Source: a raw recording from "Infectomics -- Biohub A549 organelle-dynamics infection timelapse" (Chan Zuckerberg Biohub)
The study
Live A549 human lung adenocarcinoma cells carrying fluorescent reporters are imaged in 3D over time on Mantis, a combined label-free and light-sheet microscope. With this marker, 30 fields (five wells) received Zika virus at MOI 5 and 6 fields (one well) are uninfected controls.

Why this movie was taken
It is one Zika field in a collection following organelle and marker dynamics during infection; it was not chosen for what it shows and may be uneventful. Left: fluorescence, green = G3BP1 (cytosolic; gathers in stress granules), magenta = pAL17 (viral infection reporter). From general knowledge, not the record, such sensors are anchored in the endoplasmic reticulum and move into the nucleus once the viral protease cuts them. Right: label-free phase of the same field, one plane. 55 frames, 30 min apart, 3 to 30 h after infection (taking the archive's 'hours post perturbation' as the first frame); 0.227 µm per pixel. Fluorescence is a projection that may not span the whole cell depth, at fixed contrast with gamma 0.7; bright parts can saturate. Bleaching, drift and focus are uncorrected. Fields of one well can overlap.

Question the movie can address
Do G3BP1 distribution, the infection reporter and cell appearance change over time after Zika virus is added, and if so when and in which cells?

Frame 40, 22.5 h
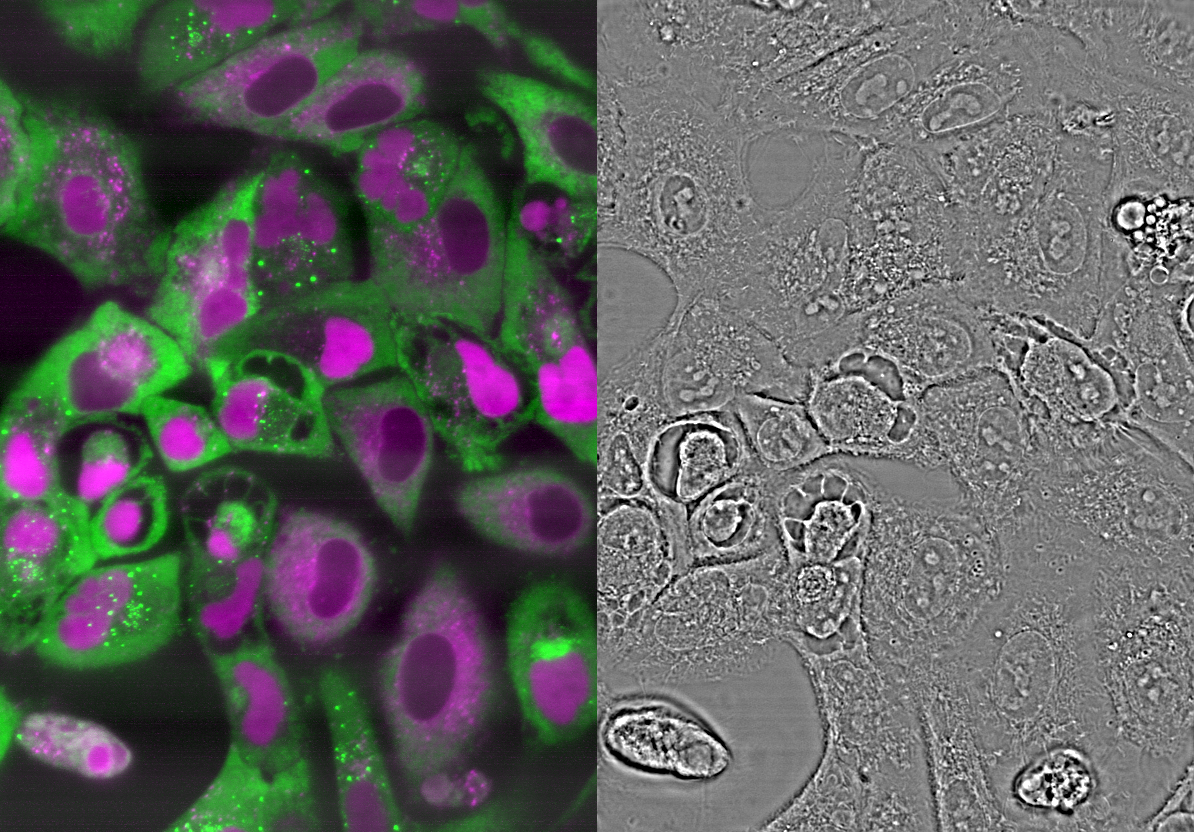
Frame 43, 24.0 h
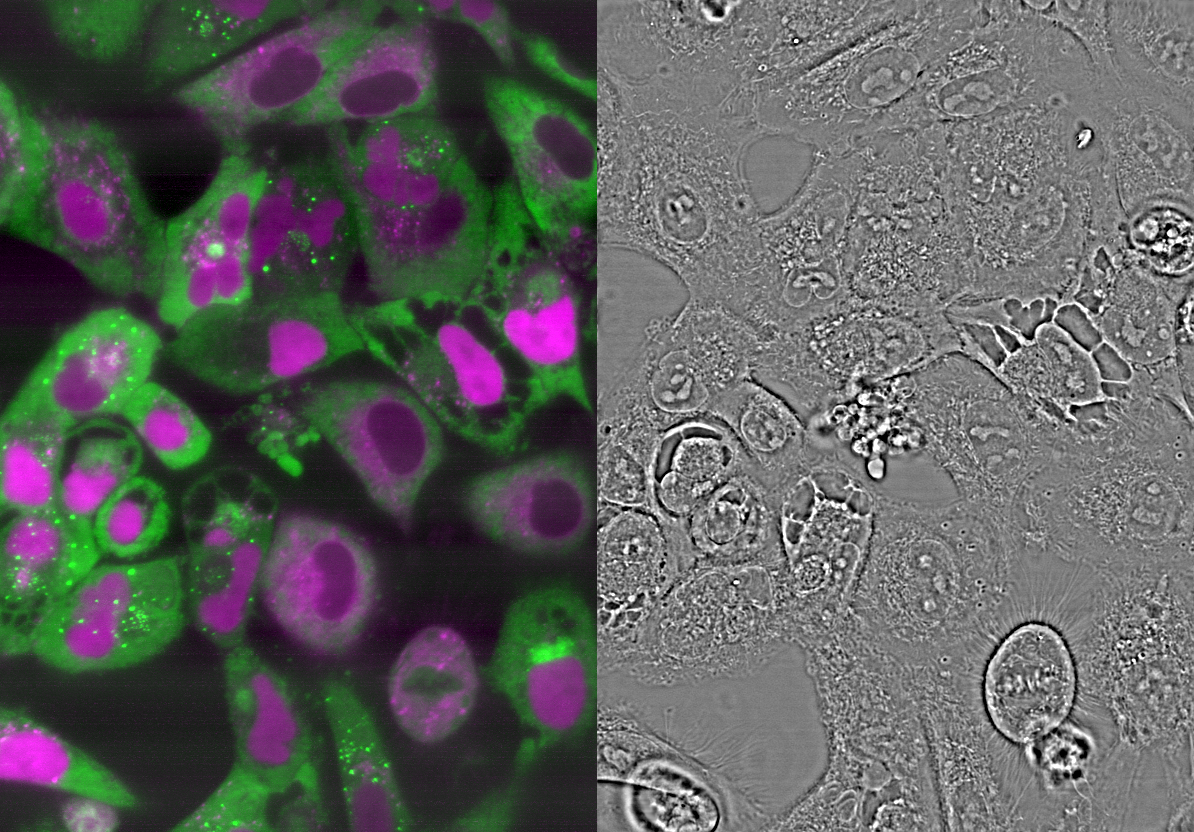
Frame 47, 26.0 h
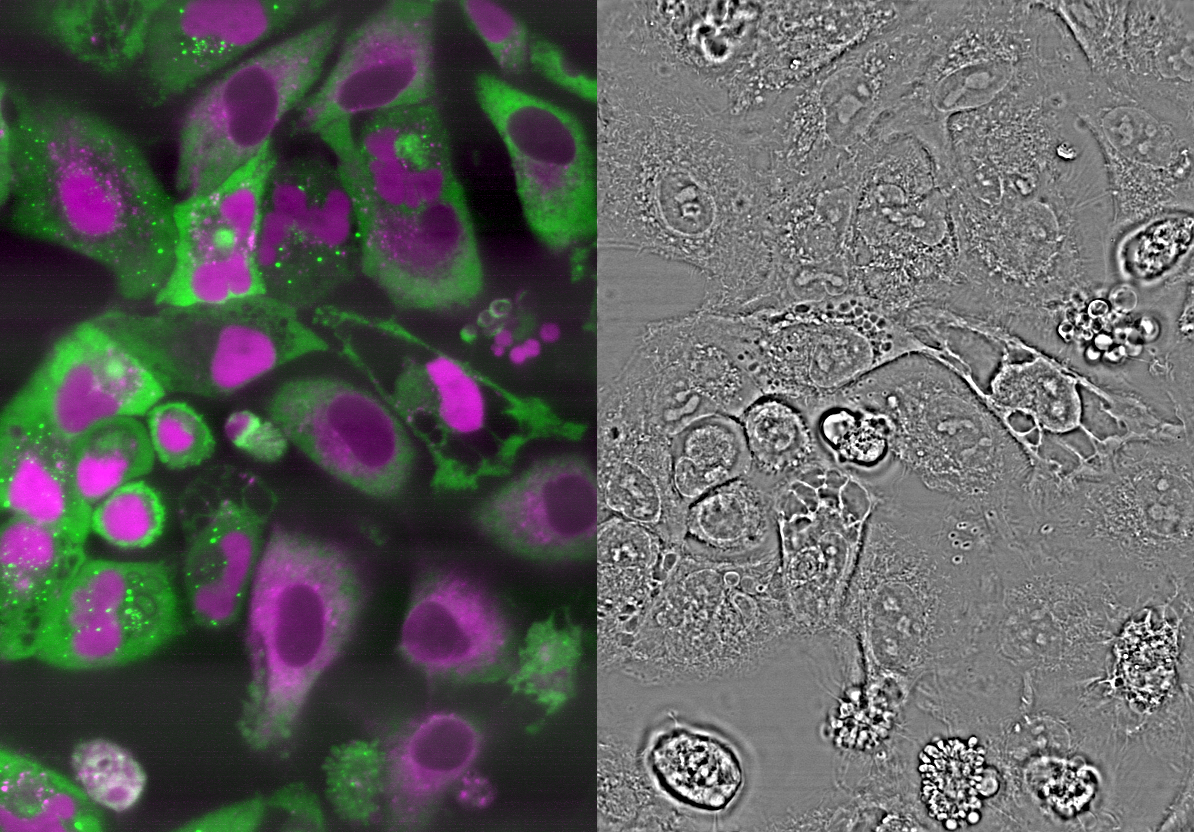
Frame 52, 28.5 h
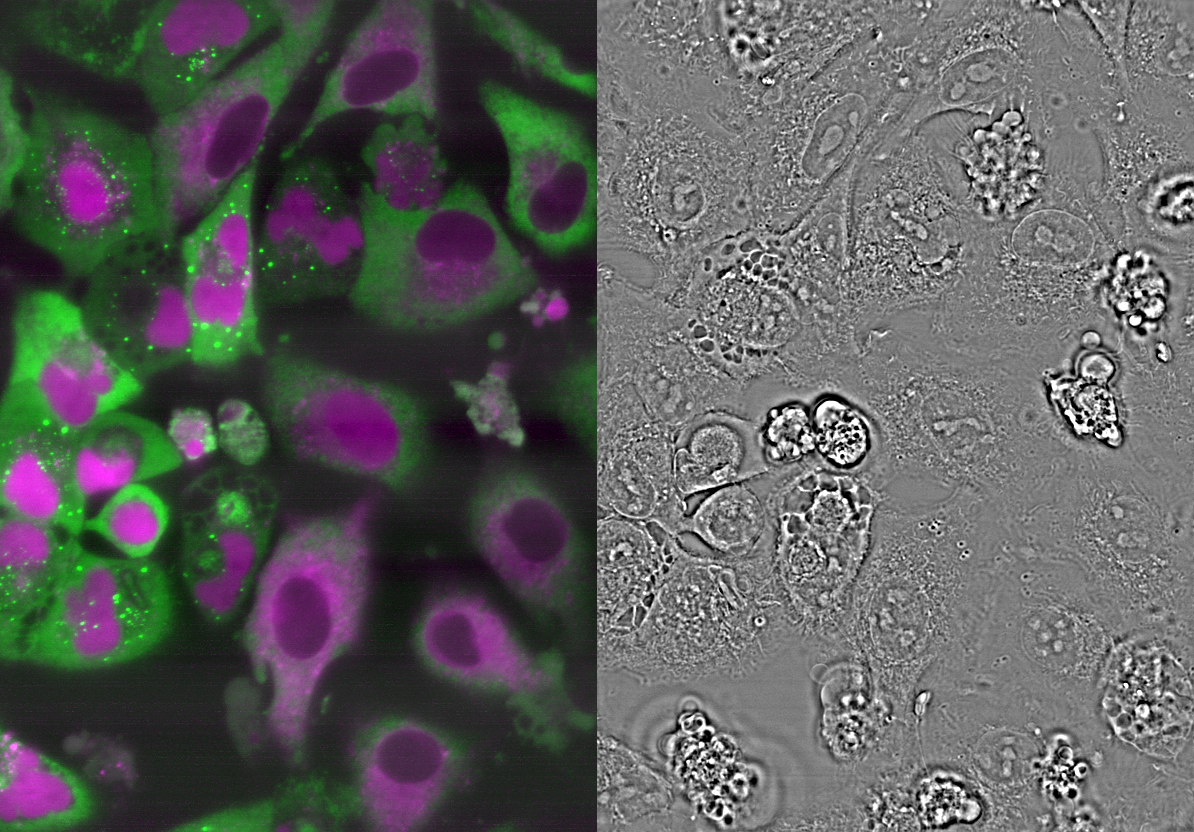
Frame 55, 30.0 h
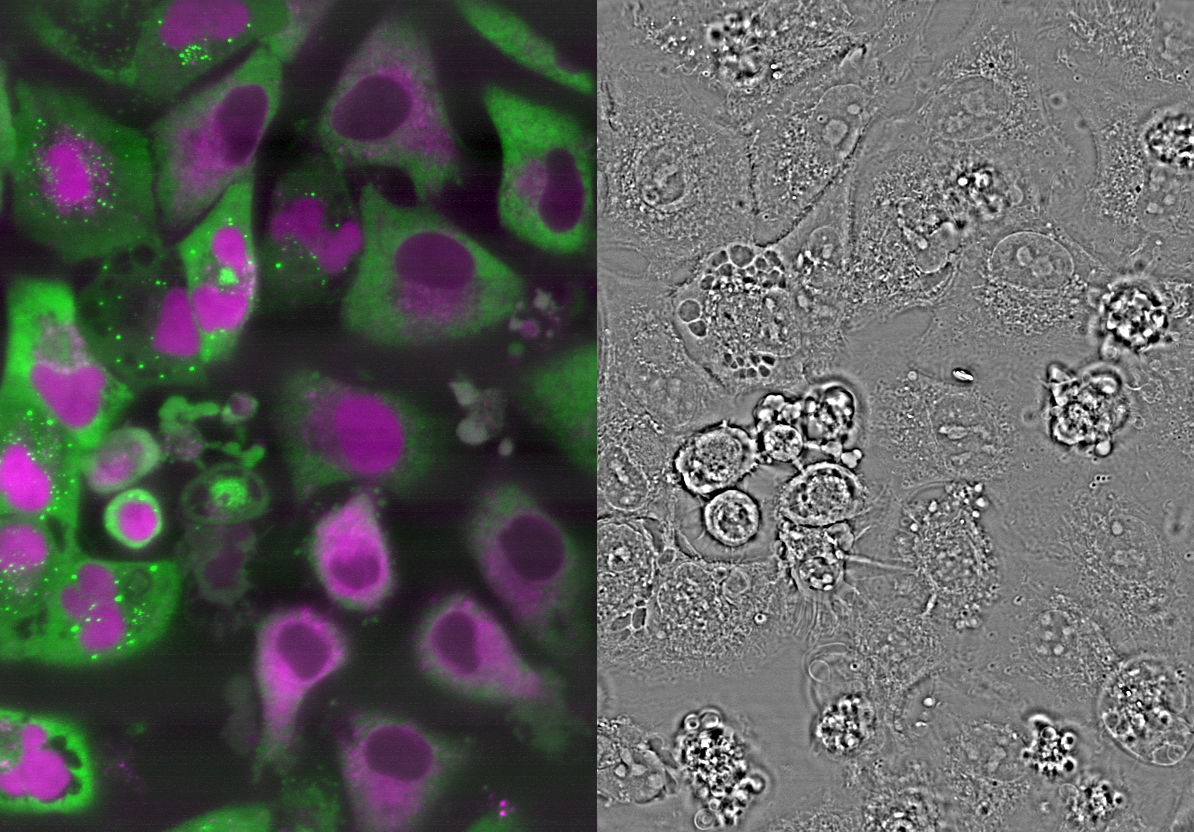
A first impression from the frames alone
G3BP1 cycles twice from scattered foci to one internuclear body in a single living cell. Seen: peripheral foci at 23 h largely give way to one dense round body at 23.5-24 h. The body fades from 26.5-27.5 h. At 28 h the cytoplasm turns finely granular, at 28.5 h it holds fewer, larger foci, and by 30 h a dense body is back at the same site. The order foci then body repeats, about 6 h apart. Inference: this looks like renewed nucleation, coarsening and inward collection of one G3BP1 pool, not a one-way aggregate. Stress-granule oscillation is known for hepatitis C virus, while flaviviruses usually suppress granules, so cycling under Zika would be notable. A body moving out of the projected depth could mimic part of it.

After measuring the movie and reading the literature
Stress protein fills, leaves, refills one site
In one Zika-infected lung cell, the stress-granule protein G3BP1 twice appeared as scattered granules and then as one dense patch beside the nucleus, and two other infected cells also lost and regained such a patch, at least in part.

Not tested: full depth, movement between frames, and any marker of stress granules, viral RNA, centrosome or Golgi. What follows is description from projected images, with mechanism inferred.

The observation is real in the one cell named. Scattered foci dominate at 23 h, a dense body between the nuclear lobes peaks at 25 h and is nearly gone by 27 h, fine granules appear at 28 h, and a body is back in the notch by 30 h. Body excess runs 34, 232, 36, 171; foci intensity peaks at 23 and 28.5 h. In this cell nuclear edges stay sharp, the cytoplasm does not dim with the body, and the emptied site stays visible, so loss by projection is unlikely though not excluded. Clipping lowers the peaks.

Collection of foci into one aggregate is only partly supported. The site is faintly enriched before the first foci, and empties about an hour before the second burst. No foci could be followed inward.

Of about ten body-bearing infected cells inspected by eye in four fields, one shows two foci-then-body rounds and three show loss with at least partial regrowth: this cell, one in D5 (body over cytoplasm 1.45, 0.86, 1.51, 0.71, 1.69) and one in B5 (2.33, 1.37, 2.07). Several measurements go against a simple exchange with foci. Body-spot correlations are weak, -0.14 to -0.34. The first B5 step dims the cytoplasm equally and could be focus or vacuolation. A left-edge B6 cell gives opposite answers by level and by ratio and is not counted. The sister's body fades without a clear burst. In two cells body and foci coexist. C6 bodies are steady. Foci density rises in four of four infected fields and stays at its low starting level in two of two controls, where no bodies were seen in sampled frames.

The best account is a lasting site that reversibly fills with G3BP1. It may be a Zika replication or assembly region: the nearest paper opened puts G3BP1 with dsRNA, NS5 and envelope in fixed cells (PMC6613768), and another links G3BP1 condensation of viral RNA to disrupted replication organelles (PMC10830107). A centrosomal or Golgi-area site remains open. Timing fits eIF2α phosphorylation peaking at 24 h (PMC10653888, abstract), but that was not imaged.

Repeated stress-granule assembly in hepatitis C infection is recalled, not found by search. What is left as possibly new is small: live loss and regain of G3BP1 at one site in three Zika-infected cells. Next: full-depth stacks, dsRNA and TIA1 staining at full and empty moments, and minute-scale imaging.

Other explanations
1. Peripheral foci collected inward and fused (first reader). For: speckles condense at the site as foci fall, twice in 1 cell; D5 lower cell does it once. Against: no foci seen travelling; site enriched before foci; B5 body grows for hours with almost no foci. About 0.25 as main route. Untested at this frame rate.
2. Body moving out of the projected depth. For: projection may be partial; B5 body and cytoplasm dim together. Against, in the narrow cell only: steady nuclear edges, site visible in place, dilute level does not dim with the body. About 0.1 there; about 0.3 for the B5 step.
3. Centrosome, aggresome or Golgi-area site, not viral. For: position in nuclear notch, ringed by reporter puncta. Against: no such bodies seen in 2 controls. About 0.35.
4. Late-infection or dying-cell effect. For: B5 and D5 cells vacuolate. Against: narrow cell is attached and not vacuolated. About 0.15.
5. Foci are RNase L-dependent bodies, not stress granules. Untested.
6. Tagged G3BP1 exaggerates condensation. Cannot be excluded; tagged controls show no bursts.

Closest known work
Nearest opened: PMC6613768 (passages): fixed Huh7 cells one day after Zika at MOI 5; G3BP1 localises with dsRNA/NS5, co-fractionates with replication complexes and colocalises with E. Same: G3BP1 at a candidate viral site. Differs: fixed, no time course. What is left as new: in live cells such a site can lose and regain G3BP1, if it is the same site, which is untested.
PMC10830107 (passages): stress granules assembled in response to Zika or West Nile; G3BP1-dependent viral RNA condensation correlates with disrupted replication organelles. No repeated cycling in the passages read.
PMC10653888 (abstract only): eIF2α phosphorylation in dengue and Zika peaks at 24 h, PKR-dependent.
PMC8857493 (abstract only): flavivirus recruits VCP-NPL4 to disassemble stress granules.
PMC5066959 (abstract only): rabies stress granules next to viral factories.
Stress-granule oscillation in hepatitis C infection: memory only; three searches did not return the primary paper. It is the likely precedent for repeated rounds and may extend to flaviviruses in papers I could not reach.

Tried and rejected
Otsu masks failed because neighbours touch; hand outlines used. Automated spot counts in other cells include nuclear specks and edges; correlations weak. Sister-cell spot count contaminated and unused. B6 left-edge cell dropped from the recurrence count: ratio rises when level falls, ring contaminated, clipped. Regular 6 h rhythm rejected: one cell, two rounds, second truncated. Repeated frames, clipping and loss of focus rejected for the narrow cell only.

